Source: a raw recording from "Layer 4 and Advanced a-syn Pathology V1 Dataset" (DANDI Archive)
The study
Mice received alpha-synuclein preformed fibrils (PFFs), which seed Lewy-like aggregates, in primary visual cortex (V1). Neuronal calcium was then imaged in vivo, in layer 4 at 3-6 months after injection and, in a different mouse line, at 11-13 months.

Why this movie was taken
It is one of many runs collected to follow V1 activity over time after injection. This is a spontaneous run in live Scnn1a-Cre:GCaMP8s mouse 1086 at 4 months; the file does not say whether it received fibrils or was a control. GCaMP8s, mainly in layer 4 excitatory neurons, brightens when they fire and does not label aggregates. Left: two-photon fluorescence, fixed contrast. Right: same field, rise above each pixel's 30th percentile in the clip (dF/F), black 0% to white +98%; fine speckle is noise, embossed edges are tissue motion. The clip covers 59.6 s in 150 frames, each averaging 4 raw frames taken at 10 Hz (raw frames 1269-1868 of 3000), so faster changes are blurred. Frames were rigidly aligned, resized and smoothed. No scale is recorded; orientation may be rotated or mirrored.

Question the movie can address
Which cells change in brightness during a spontaneous run, when, and how are those changes distributed across the field and in time?

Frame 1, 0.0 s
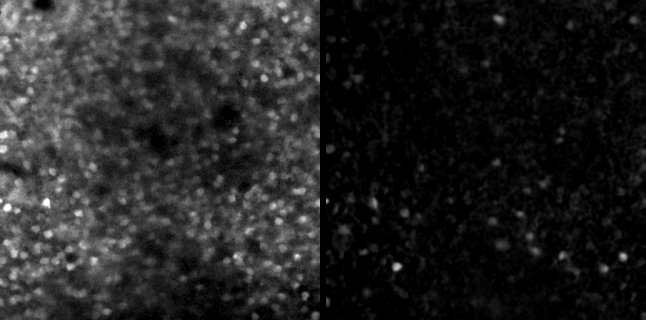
This is a sheet of layer 4 in the primary visual cortex of a living mouse, packed with small excitatory neurons whose bodies appear as closely spaced bright dots in a hazy background, probably neuropil and out-of-focus cells. In healthy cortex these neurons receive visual input from the thalamus, excite one another, are restrained by local inhibitory cells (largely unlabelled here), and pass activity to other layers. When a neuron fires, calcium enters through voltage-gated channels and binds GCaMP8s, which brightens. The small dark gaps are probably blood vessels; the broad dim zone could be shadow from a vessel above or weaker expression, so dimness there need not mean silence.

The run asks which neurons fire spontaneously, and whether they do so alone or together. Fibril-seeded alpha-synuclein could disturb that balance, but this animal's treatment is unknown and aggregates are invisible.

At the start the network is sparsely active. About twenty cell-sized spots stand above their own baseline, a few strongly, nearly all of them in the lower half of the field and on both its sides, while most neurons sit near baseline. Many resting-bright cells show little rise, so high baseline probably reflects expression or resting calcium rather than current firing. One frame cannot show whether these rises are beginning or decaying.

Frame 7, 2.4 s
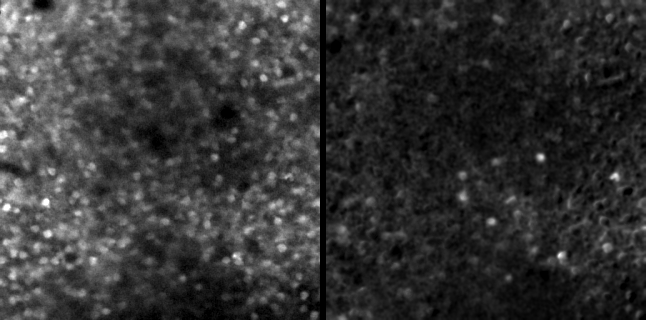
Individual layer 4 neurons take turns firing rather than joining one network-wide burst. One neuron rises sharply between 0 and 0.4 s, stays high for over a second, then dims. Another, already active at the start in the lower part of the field, peaks by 0.8 s and is back near baseline by 2.4 s. A third builds from about 1.2 s to a peak near 2 s, while one closer to the field's edge appears abruptly at 2 s.

The fast rise probably reflects a short spike burst and the gradual climb repeated spikes adding calcium. Decay reflects calcium clearance and its unbinding from the sensor, so brightness outlasts firing. One cell stays elevated throughout, probably through continued firing.

By 2.4 s two neighbours in the centre are also up, too few to show coordination. The background lifts too, but it did so briefly at 0.4 s, and embossed edges now indicate tissue motion, so this is not secure evidence of neuropil activation.

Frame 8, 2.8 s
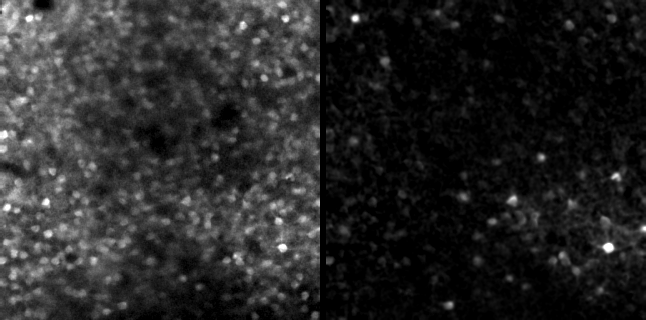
A new set of layer 4 neurons becomes active together, with the strongest response in the lower part of the field near one side. There, a neuron modestly raised at 2.4 s becomes one of the brightest cells by 2.8 s, probably through a spike burst. Another at the nearby field edge follows the same course, and a third brightens toward the centre. Weaker cell bodies and a diffuse haze rise around them, hinting at local co-activation through shared input or recurrent excitation, though 400 ms averages cannot give firing order. A separate neuron in the far upper corner, also just beginning to rise at 2.4 s, becomes intensely bright, so activity is not confined to this patch.

Meanwhile, of the two central neighbours, one falls almost to baseline while the other stays moderately raised, so their activity separates. The field-wide background drops as the embossed edges vanish. The earlier lift could have come from a small change in depth or from neuropil firing across the field, which in mouse V1 is highly coherent over at least 200 µm (PMC5519560); the frames do not decide between them. The drop also exaggerates some of the apparent decays.

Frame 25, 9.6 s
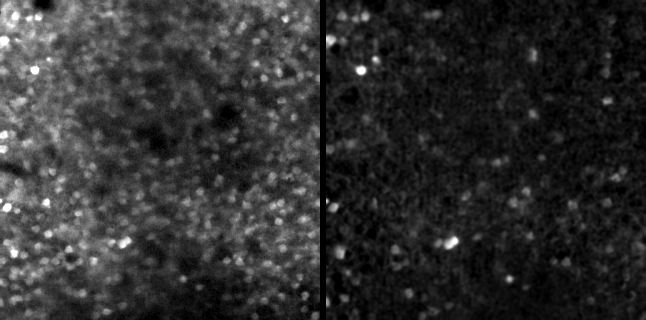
Layer 4 activity moves on to new small groups of neurons, still without recruiting the whole field. The patch active at 2.8 s is largely quiet by 4.0 s: its brightest neuron has fallen to a moderate level and the local haze is gone, so any shared drive there was brief. Meanwhile the upper-corner neuron gains an active neighbour, and both stay raised past 6 s, probably through repeated firing. A lone neuron in the lower middle, up at 4.0 and 5.2 s, fades by 7.2 s.

The clearest joint event comes at 8.0 s, when three touching cells brighten strongly together. One of the larger pair was already creeping up from 7.2 s, while the smaller cell jumps from baseline within a single 400 ms step. By 9.6 s the smaller one has dimmed while the larger pair stays bright. Shared input or mutual excitation could link them, though one occurrence cannot exclude coincidence or signal spilling between adjacent cells. By 9.6 s another loose group has lit near the upper corner.

The background rises at 6.0–7.2 s, vanishes by 8.4 s and returns. It lifts across the whole field at once, as coherent neuropil activity or a small depth change would, so it is not evidence by itself of network-wide firing in cell bodies.

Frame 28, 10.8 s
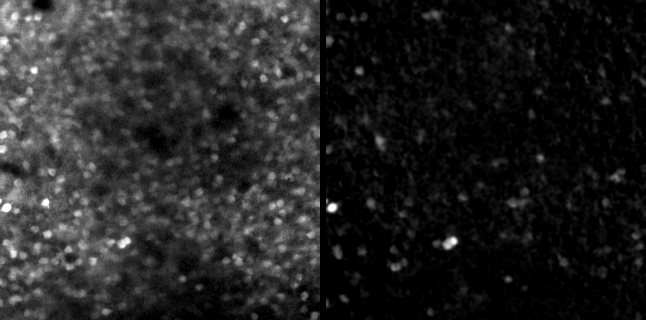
The loose upper-corner group stops firing, or nearly so, while a different neuron takes over further down the same edge. The group's brightest cell falls steeply until 10.4 s and then levels off, its smaller companion sinks almost to baseline, and the cell at the field margin dims too. That shape fits calcium clearance after a burst. The parallel fall could reflect shared drive ending, or simply similar sensor decay. The field-wide background also drops, but too little to explain the brightest cell's loss.

The edge neuron, moderately raised at 9.6 s, jumps by 10.0 s and stays bright to 10.8 s, probably through a burst followed by further spikes. The touching pair also stays high, now for over two seconds. GCaMP8s signals in mouse V1 typically halve within about 0.15 s once drive ends (PMC10060165), so firing probably continues. Between the two edge sites, a weaker, irregular spot grows from 10.0 s; it may be a cell starting to fire, although tissue motion could distort it.

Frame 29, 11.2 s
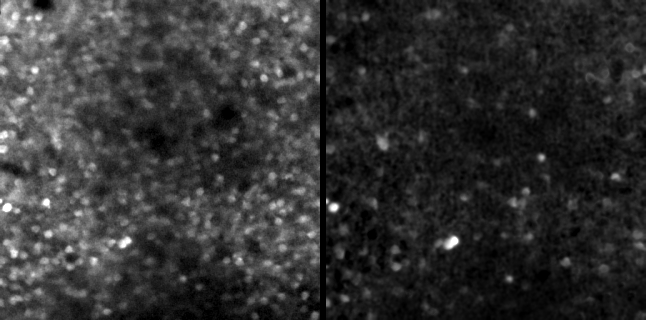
Layer 4 firing stays sparse, and no new group is clearly recruited. The background lifts across the whole field while most resting cell bodies do not stand out further. Thin rims and curved outlines around cells near the upper side suggest a local change in position or depth, but the wider lift could equally be coherent neuropil activity. Modest rises in several isolated neurons, including one right of centre, are therefore only tentative signs of firing.

The touching pair stays strongly raised despite the shift, which supports continued firing. The edge neuron remains bright but looks slightly weaker, perhaps because its burst is ending. The brightest cell of the former upper-corner group no longer rises even as its surroundings do, so its own signal is probably still falling as calcium clears. The irregular spot between the edge sites persists, making an active cell somewhat more plausible there, though its identity stays blurred.

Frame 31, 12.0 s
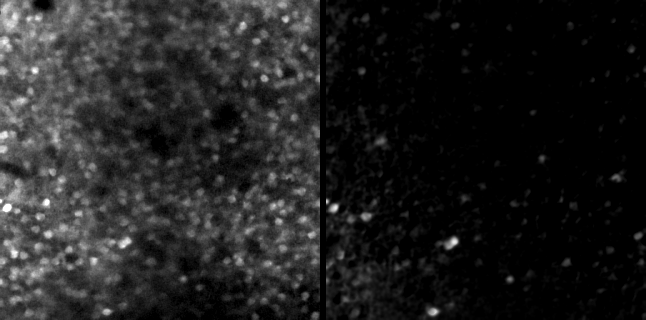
A layer 4 neuron at the lower margin fires abruptly between 11.6 and 12.0 s. It goes from a faint rise to one of the strongest in the field while the background falls, so a spike burst is more likely than a field-wide change. A second neuron, just inward of the active edge neuron, also brightens by 12.0 s. The two lie well apart, so their similar timing is weak evidence for shared drive.

The touching pair stays raised, now for about four seconds, favouring repeated firing, though its slight dimming may be partly the general drop. The edge neuron has also weakened since 11.2 s. The isolated cell right of centre fades but remains above its surroundings, making real activity there more plausible.

Most of the field sinks to or below baseline. Falling neuropil activity and a small depth change could both do this, and the frames do not separate them; active cells stay visible, so the network has not fallen silent. The faint haze left in the lower corner could be local neuropil activity.

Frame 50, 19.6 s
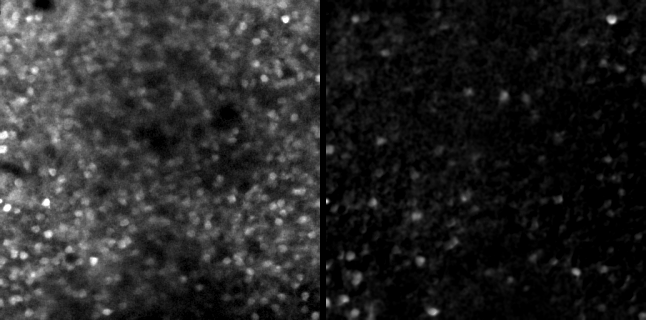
Layer 4 activity keeps changing hands among scattered neurons, and the longest joint event ends. The touching pair dims through 13.2 and 14.4 s and is only faintly raised by 17.2 s, so repeated firing probably slowed before calcium cleared. Between the pair and the edge neuron, one cell peaks near 13.6 s and fades by 16.0 s. Another then lights nearby at 16.0 s and is nearly gone by 18.4 s. Both look like brief, separate bursts.

The lower-margin neuron is intensely bright from 13.2 to 14.0 s and high to 15.2 s. It then sinks to less than half by 16.4 s without reaching baseline, and climbs partway back by 19.6 s. This suggests slowed then renewed spiking rather than one slow decay. A neuron in the opposite upper corner also becomes strongly active between 18.4 and 19.6 s.

In the dim upper centre, one weak spot is present at 18.4 s and two more join by 19.6 s, supporting the view that this zone is not silent. Embossing at 17.2–18.4 s again points to motion, so the faintest rises remain uncertain.

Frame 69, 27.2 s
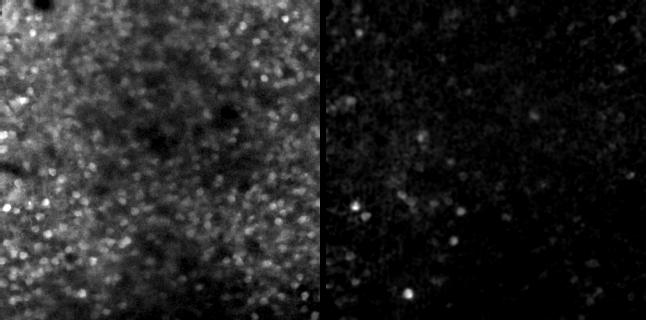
A local group of layer 4 neurons now fires nearly together, giving the clearest co-activation so far. From 20.0 s three well-separated cells in the lower part of the field rise, strong by 20.8 s, one of them already moderately raised at 19.6 s, with haze around them. By 22.0 s two nearby sites join as two of the first three dim. The stronger of these is the touching pair that fired at 8 s: it climbs from 21.2 s and both members are lit again, with the smaller third cell hardly involved. A second joint episode makes chance less likely for that pair, though spill between touching cells remains possible. The staggered recruitment of the wider group fits shared input or local recurrent excitation, and its spacing argues against simple spill, but the 400 ms averages cannot show who drives whom.

The members separate afterwards: one early cell and the pair stay bright to 24.0 s, probably through further spikes, and another early cell flickers up again at 25.2–25.6 s. Most of the group is weak by 26.0 s, when the background is also low.

The upper-corner neuron stays high to 24 s, then fades almost to baseline by 27.2 s. One weak spot in the dim upper centre persists, further evidence of activity there. At 27.2 s a neuron near the lower margin and another toward the side, with a weaker neighbour, have newly fired.

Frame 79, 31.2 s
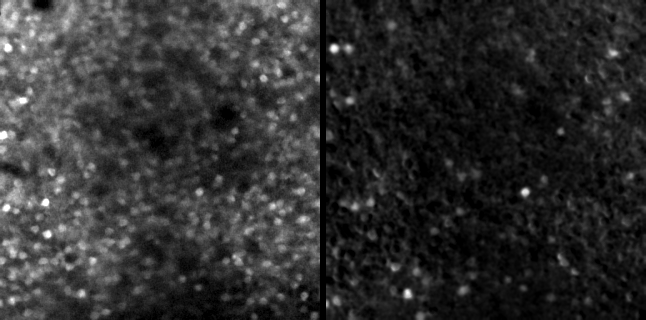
Layer 4 firing breaks up again after the joint event, with some neurons sustaining activity while others fire briefly. The lower-margin neuron stays raised throughout these four seconds despite swings in the background, so it probably keeps spiking.

Toward the side, the bright neuron's weaker neighbour catches up by 28.0 s, and both fade to weak levels by 30.0 s as a third cell close by begins to rise. That cell peaks near 30.4 s and is faint by 31.2 s. This sequence could reflect local excitation or shared input, but independent bursts would look the same.

Elsewhere, an isolated neuron right of centre switches on between 28.4 and 28.8 s and stays bright, and another beside the dim zone rises by 30.0 s. A cell along the side in the upper field, moderate at 29.6 s, is among the strongest from 30.0 to 30.8 s. Near the upper corner, a neuron active from 28.0 s weakens by 30.0–30.4 s, then brightens again alongside its neighbour at 30.8 s, possibly a second burst. However, the background lifts and embossed edges are present then, so the fainter new rises could be motion.

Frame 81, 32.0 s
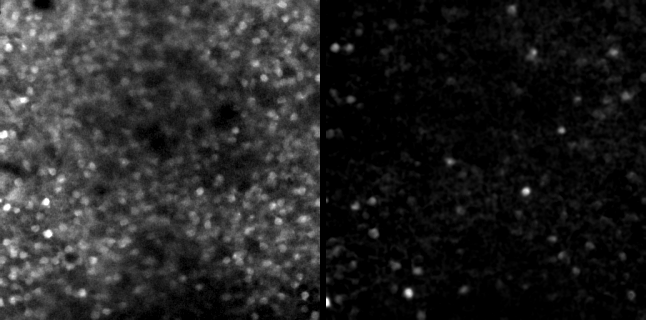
Layer 4 firing stays sparse as the tissue settles, which helps separate real activity from motion. The embossing and most of the background lift are gone by 31.6 s, yet the two neighbours near the upper corner remain clearly raised, supporting a real second burst in the brighter one. Both then dim through 32.0 s, the brighter one more, probably as calcium clears after their spikes, though the falling background adds to the apparent loss.

Of the faint central trio present at 31.2 s, two largely vanish, while the third brightens by 32.0 s against a darker background, so it has probably fired again after a rise at 30.4 s. In the upper field, one neuron strengthens and another appears at the margin at 32.0 s. Their similar timing could reflect shared input, but they are too few and too far apart to establish it.

The isolated neuron right of centre and the lower-margin neuron stay strongly raised, consistent with continued spiking. Another cell, cut by the field edge near the lower corner and already up before 31 s, is brighter still from 31.6 s.

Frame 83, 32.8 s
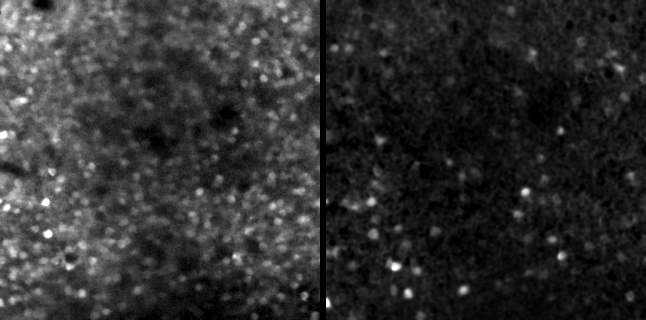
A new, loosely spaced set of layer 4 neurons in the lower field becomes active together, while some earlier cells wind down. The strongest, beside a small dark gap that is probably a vessel, climbs modestly by 32.4 s and sharply by 32.8 s. Because its rise begins before the background lifts, a spike burst is likelier than a field-wide change. A neuron near the lower margin and another further across the lower field also jump by 32.8 s, and a cell just below the bright neuron right of centre strengthens over both steps. Their overlap could reflect shared input or recurrent excitation, but each 400 ms average hides the firing order.

The long-active lower-margin neuron dims by 32.8 s and the central cell fades too, even as the background rises, so their spiking has probably slowed. The lift at 32.8 s leaves cell-sized dark patches where some bodies do not rise with the tissue around them. Coherent neuropil activity or a slight depth change could produce it, so the weaker new spots, and the change of shape near the upper side, stay uncertain.

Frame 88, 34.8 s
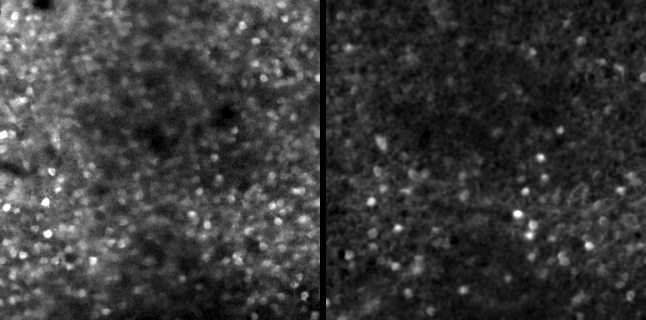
Layer 4 activity shifts from the lower-field set to a local group right of centre, where neurons join one after another over about 1.5 s, and then broadens. The bright neuron there stays raised but weakens somewhat, while the cell just below it jumps at 33.6 s and remains among the strongest to 34.8 s. A third, lower still, appears at 33.6 s and strengthens by 34.4 s, when a touching neighbour begins to rise; another above the group also brightens clearly at 34.4 s. The first steps occur as the background falls, so they are probably spike bursts. The staggered order fits local recurrent excitation or shared input, but chance overlap is possible.

At 34.4–34.8 s the whole field lifts by about 20% while more cells stand above their surroundings than at any earlier time, on both sides of the lower field. Broadly shared drive, with neuropil activity behind the haze, could explain this. A small depth change could add to it, and the individual faint rises are uncertain. The neuron beside the probable vessel and the other lower-field cells fade after 32.8–33.2 s even as the field brightens, consistent with calcium clearing after their bursts, and the cell cut by the field edge also declines.

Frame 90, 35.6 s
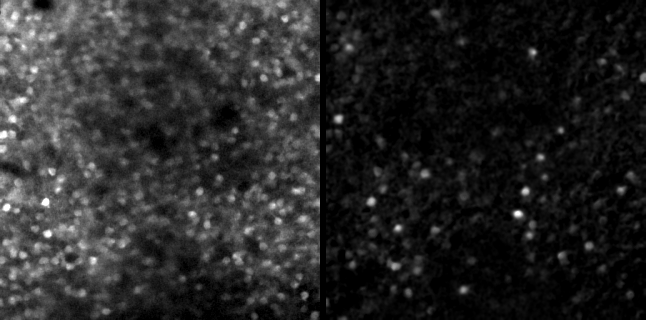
The local group right of centre breaks up as its neurons stop firing at different times. The cell that jumped at 33.6 s remains the strongest, and the neuron just above it holds its level while the background falls, so both probably keep spiking. The touching pair below them fades together over both steps, more than the background drop alone would explain, and the neuron above the group weakens too. Calcium clearance after short bursts fits these losses, so any shared drive was brief or sustained only two members.

Elsewhere, a neuron near the field's side, already climbing at 34.8 s, rises steadily through 35.2 s to become strong by 35.6 s, and one in the upper field stays raised. Both stand out more as the background falls, which supports real firing, but they are too far apart to suggest a joint event.

Most weak rises and curved outlines fade with the field-wide lift, so they belonged to whatever raised the whole tissue, neuropil activity or a change of depth, rather than to separate bursts; an irregular spot toward the side nearly vanishes with them.

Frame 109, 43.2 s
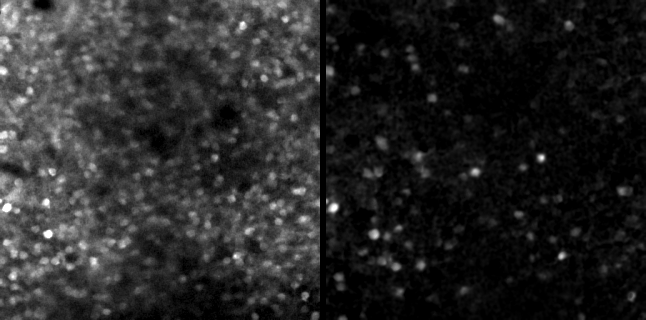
Layer 4 firing passes from the group right of centre to new neurons toward one side, then spreads more widely. In that earlier group, the strongest cell drops through 36.8 s and briefly revives at 39.6–40.0 s, so it probably fired again. The one just above it stays up past 39.2 s and fades only afterwards, consistent with longer spiking.

Toward the side, one neuron peaks at 36.8 s, dips, rises again at 38.4 s and is gone by 40.8 s, probably two bursts. A second, in the lower field, jumps from weak to very bright by 38.0 s, stays high past 39.2 s, then decays. Higher up the same side, one cell flares at 38.4 s and the neuron near the upper corner at 40.0 s. By 41.6–42.0 s a neuron at the field edge and another nearby, the second a step ahead, are strongly raised, and they remain bright at 43.2 s. Shared drive is possible, but coincidence would look the same.

By 43.2 s the neuron above the former group, one near the centre and one in the lower field have fired, with weaker cells in the upper field. At 39.2 s the background sinks and crescents surround many cells, pointing to motion rather than network silence.

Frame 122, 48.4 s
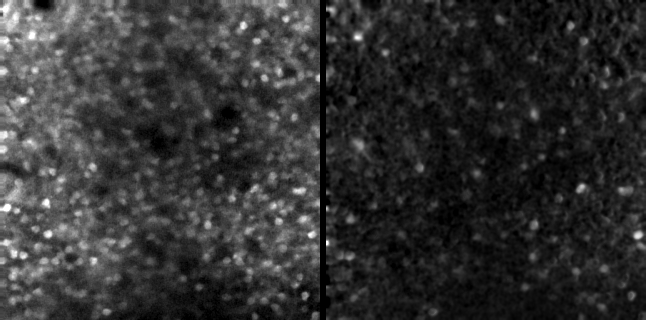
The side cluster that was firing at 43.2 s winds down, and layer 4 activity passes to scattered neurons elsewhere. The neuron at the field edge peaks near 44.0 s and then falls, and its bright neighbour fades steadily over the same period, as expected when calcium clears after a burst. Later brightness along this margin is striped and is probably displacement.

New firing overlaps this decline. By 44.0 s one cell within the cluster has jumped, and so has a neuron just beside the bright one right of centre. That pair is bright together at 44.8 s and weak by 46.8 s, which could reflect shared drive, though the second began later.

Near the upper corner, one neuron stands out from 45.6 to 47.6 s, then dims as another close by fires at 48.4 s. A cell beside a probable vessel climbs from 46.8 s, and two toward the opposite side are strong by 48.4 s. Crescents at 45.6 and 47.6 s mark repeated tissue motion, so weak rises and exact decay times are unreliable.

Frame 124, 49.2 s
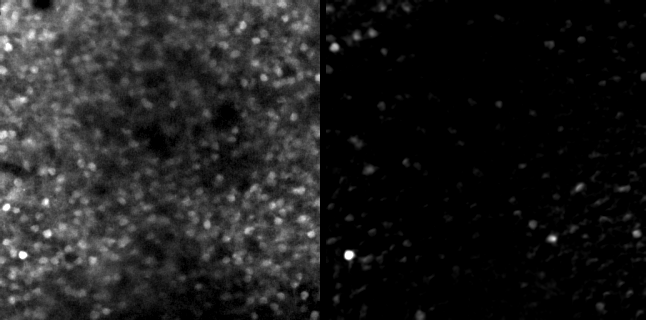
Layer 4 firing switches to a few new neurons within one 400 ms step, without drawing in the wider network. By 48.8 s a neuron in the lower field, moderately raised at 48.4 s, jumps to the top of the display range and stays there at 49.2 s as the background collapses, so an intense spike burst is likely. A second, at the far side of the lower field, also appears at 48.8 s and remains bright.

Near the upper corner, the cell that fired at 48.4 s is joined at 48.8 s by one neuron on either side. It then dims while they remain raised. This staggered recruitment, in a region that has hosted earlier groups, fits shared input or local recurrent excitation, though chance is possible. The strongest of the three is the corner neuron that also fired at 28–32 and 40 s.

The two strong cells opposite and the one beside the probable vessel fade by 49.2 s, probably through calcium clearance exaggerated by the background drop. Streaked outlines then show some motion, but that does not establish why the whole field fell by about a fifth; fading neuropil activity or a depth change could contribute.

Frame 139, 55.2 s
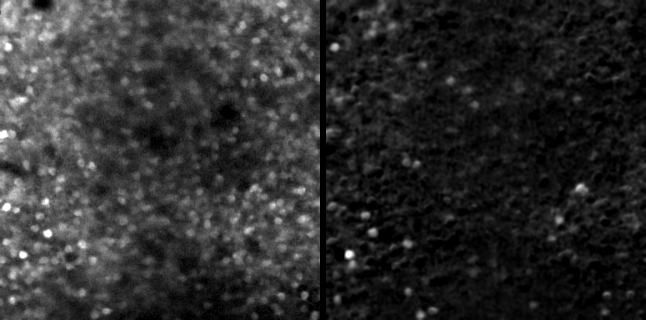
Layer 4 activity gathers into a small cluster in the lower field beside a neuron that keeps firing. That neuron, already intense at 49.2 s, weakens by 51.2–52.4 s and strengthens again by 52.8 s, so a second burst is likely, although background swings exaggerate the dip. A nearby cell switches on at 51.6–52.4 s while the background is low, which supports real spiking. By 53.2 s it is strong, and a cell touching the first neuron and two weaker ones, one beside the probable vessel, have risen. This stepwise recruitment fits local excitation or shared input, but motion at 53.2 s clouds the weaker members. The second cell has weakened by 55.2 s. A neuron at the lower margin also stays raised from 50 s, strongest at 52.8 s.

The bright upper-corner neuron stays raised for about six seconds, probably through repeated firing, and is dimmer by 55.2 s than at its 50.4–50.8 s peak. In the dim upper centre, two neurons stand out at 51.2 s against a dark background and persist weakly, further evidence that this zone is active. Further across the lower field, the neuron that appeared at 48.8 s dips by 51.6 s, peaks again at 52.8–53.6 s, and then fades as another above it strengthens.

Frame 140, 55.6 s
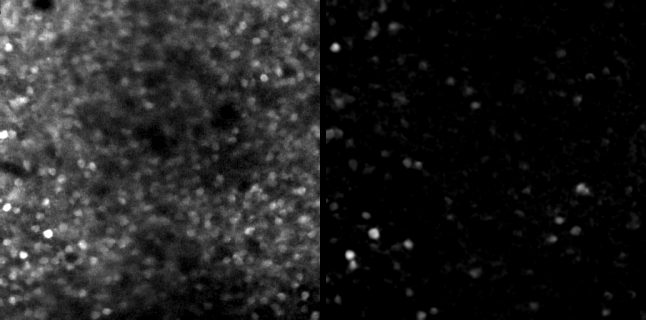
The lower-field cluster keeps firing, but its members diverge. Of its two strong neurons, the one nearer the probable vessel brightens within 0.4 s while the whole background falls, so new spikes are likely. Its partner, closer to the field margin, dims slightly, as does a smaller cell just above the brightening one, consistent with slower firing and calcium clearance exaggerated by the background drop. The cell beside the vessel holds its level.

The bright upper-corner neuron stays high or strengthens slightly against that falling background, so its dimming by 55.2 s probably did not mark the end of firing. Toward the opposite side, one neuron of a loose group weakens while two weak neighbours become clearer, a tentative hint of activity passing locally.

Embossed outlines vanish across the field together with the general haze. Settling tissue accounts for the outlines; the haze could have fallen with it or through waning neuropil activity. The persistence of many active cells argues against network silencing. The dim upper-centre neurons remain weakly raised, supporting real activity there.

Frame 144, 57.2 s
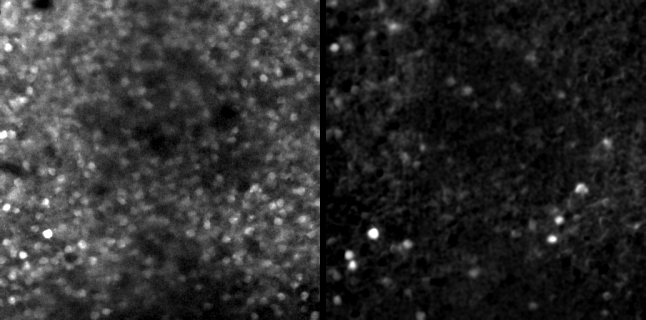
The loose group of layer 4 neurons opposite the lower-field cluster becomes more active, one member after another, strengthening the earlier hint of local activity there. Its lowest neuron brightens first, by 56.0 s, while the background falls, so new spikes are likely; it keeps climbing to 57.2 s. The cell just above it rises from 56.4 s, and the broader spot higher up, probably touching cells, strengthens by 56.8–57.2 s. A fourth member fades even as the background lifts, so the group does not act as a unit. Shared input or local excitation could produce this order, but the returning field-wide lift exaggerates the later rises and makes a new spot further out uncertain.

In the lower-field cluster, the neuron nearer the vessel stays intensely bright, consistent with repeated spiking. Its partner dims, recovers by 56.8 s, then weakens slightly, while the touching cell below strengthens sharply by 56.8 s. The upper-corner neuron sinks to a trough at 56.4 s and then climbs again by 57.2 s, by about as much as its surroundings or slightly more, so its long firing episode may be pausing rather than over.

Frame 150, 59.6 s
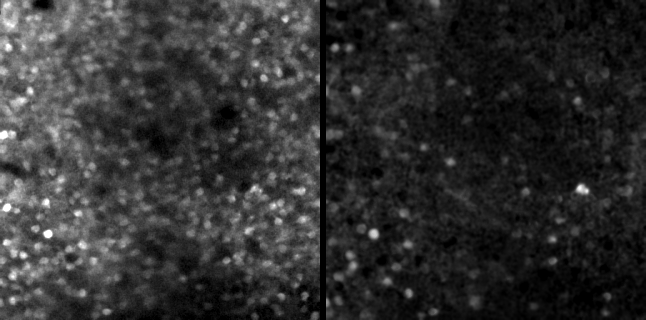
Both local groups wind down at different rates, and the layer 4 network ends the clip sparsely active. In the lower-field cluster, the intense neuron dims gradually from 58.4 s, while the touching pair and the cell beside the vessel sink to moderate or weak levels, probably as spiking slows and calcium clears. Two cells lower down rise by 58.8 s, a possible handover. In the opposite group, the lower two neurons fade, but the broad spot strengthens to 58.8 s and stays high, probably through further spikes in touching cells. The uncertain spot further out disappears.

Elsewhere, one neuron flares at 57.6–58.0 s. The upper-corner neuron brightens again at 58.0 s with its neighbour, the same two that fired together at 30.8 s, and both ease off by 59.6 s. A central cell and another in the upper field appear by 58.4 s and persist through small background changes, so they have probably fired.

Across this minute, activity passed among scattered cells and brief, loose local groups. The widest co-activation, at 34.4–35.6 s, involved a modest number of cells plus a field-wide lift, and no convincing network-wide burst of cell bodies occurred. Without known treatment, that pattern cannot be attributed to alpha-synuclein.

